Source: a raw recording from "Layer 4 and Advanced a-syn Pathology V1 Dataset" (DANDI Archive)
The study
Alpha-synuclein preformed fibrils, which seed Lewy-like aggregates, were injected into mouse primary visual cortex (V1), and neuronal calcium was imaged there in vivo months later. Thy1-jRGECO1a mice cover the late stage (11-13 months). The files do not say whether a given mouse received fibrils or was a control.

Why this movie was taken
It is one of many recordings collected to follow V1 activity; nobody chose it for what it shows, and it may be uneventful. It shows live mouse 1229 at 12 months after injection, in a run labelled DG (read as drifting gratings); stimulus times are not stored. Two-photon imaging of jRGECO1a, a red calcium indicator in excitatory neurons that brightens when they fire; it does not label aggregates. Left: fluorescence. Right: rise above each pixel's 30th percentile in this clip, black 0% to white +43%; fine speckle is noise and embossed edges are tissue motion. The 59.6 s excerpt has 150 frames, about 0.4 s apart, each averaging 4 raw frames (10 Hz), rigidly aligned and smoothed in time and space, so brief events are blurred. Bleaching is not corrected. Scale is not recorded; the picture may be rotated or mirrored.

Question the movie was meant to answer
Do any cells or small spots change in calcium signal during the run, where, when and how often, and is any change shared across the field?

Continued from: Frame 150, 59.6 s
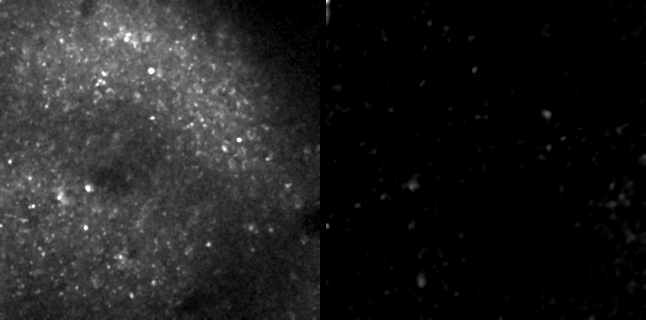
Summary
Excitatory V1 neurons fire here in sparse, brief bouts: spiking lets calcium in, jRGECO1a brightens, and clearance restores baseline. Activity moves between small groups, and many sites return. The clearest is an outer-flank cell raised at 0 s and then about every 4 s until 48 s, after which it stays quiet. The neuron beside the very bright punctum holds its calcium high from 11.2 to 14.0 s, loses it by 15.2 s, and bursts again at 40.4 to 41.2 s. An inner-edge neuron bursts near 28.0, 32.0 and 35.6 to 36.8 s, the last being its strongest, and clears by 39.2 s. Activity is densest at 12 to 17 s and 36 to 44 s, when the image is also softer for much of the time. It nearly ceases at 17.6 to 18.0, 48.8 to 49.6 and 59.2 s. Every well-followed strong transient reverses, so lasting calcium overload is not seen.

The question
Largely answered. Compact structures change in both the bright band and the lower tissue, typically for 1 to 2 s and up to 3 or 4 s. Several recur: the outer-flank cell in 12 of the first 13 four-second cycles (weakly near 8 and 28 s), a lower-tissue structure (3.2, 7.6, 13.6, 36.0, 43.2 and 57.2 s), an upper-band neuron (8.0, 28.0 and 40.4 s), and the inner-edge neuron. Changes are also shared. The number of active sites rises and falls with a strongest period of 4.0 s, and the diffuse signal peaks at 12, 16, 36, 40 and 44 s among others. Its large drops at 17.2, 28.8 and 48.8 s leave the steady puncta unchanged, so they are probably falling neuropil calcium, not lost light. Focus or depth contributes to some rises, especially at 7.6 s, 11.6 s and 36 to 43 s. Grating tuning and any alpha-synuclein effect cannot be judged.

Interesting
First, the 4 s rhythm suggests stimulus-locked firing. A similar rhythm of the whole field appears in another grating run from this mouse and in grating runs from two of three other mice, but not in this mouse's spontaneous run. In other mice, V1 neuropil follows gratings more reliably than single cells do (PMC5519560). Quite sure of the outer-flank cell's rhythm; moderately sure of the field's and of the cause. Test it with stimulus times and a blank-screen block.

Second, the inner-edge neuron's later bout is stronger and brightens thin opposite extensions. This could be bursting that recruits dendritic calcium, either normal or hyperexcitable. Moderately sure of the bouts, unsure of the dendrites. Test it with faster, higher-magnification imaging and a morphology label, comparing fibril and control mice.

Third, many puncta stay steady as nearby tissue changes by 6 to 18%. jRGECO1a is known to collect, poorly responsive, in lysosomes of V1 neurons (PMC4846379), although lipofuscin is possible in an old brain. Fairly sure they are insensitive, unsure of identity. Test it with emission spectra, unlabelled aged mice, and LAMP1 and phospho-synuclein staining.

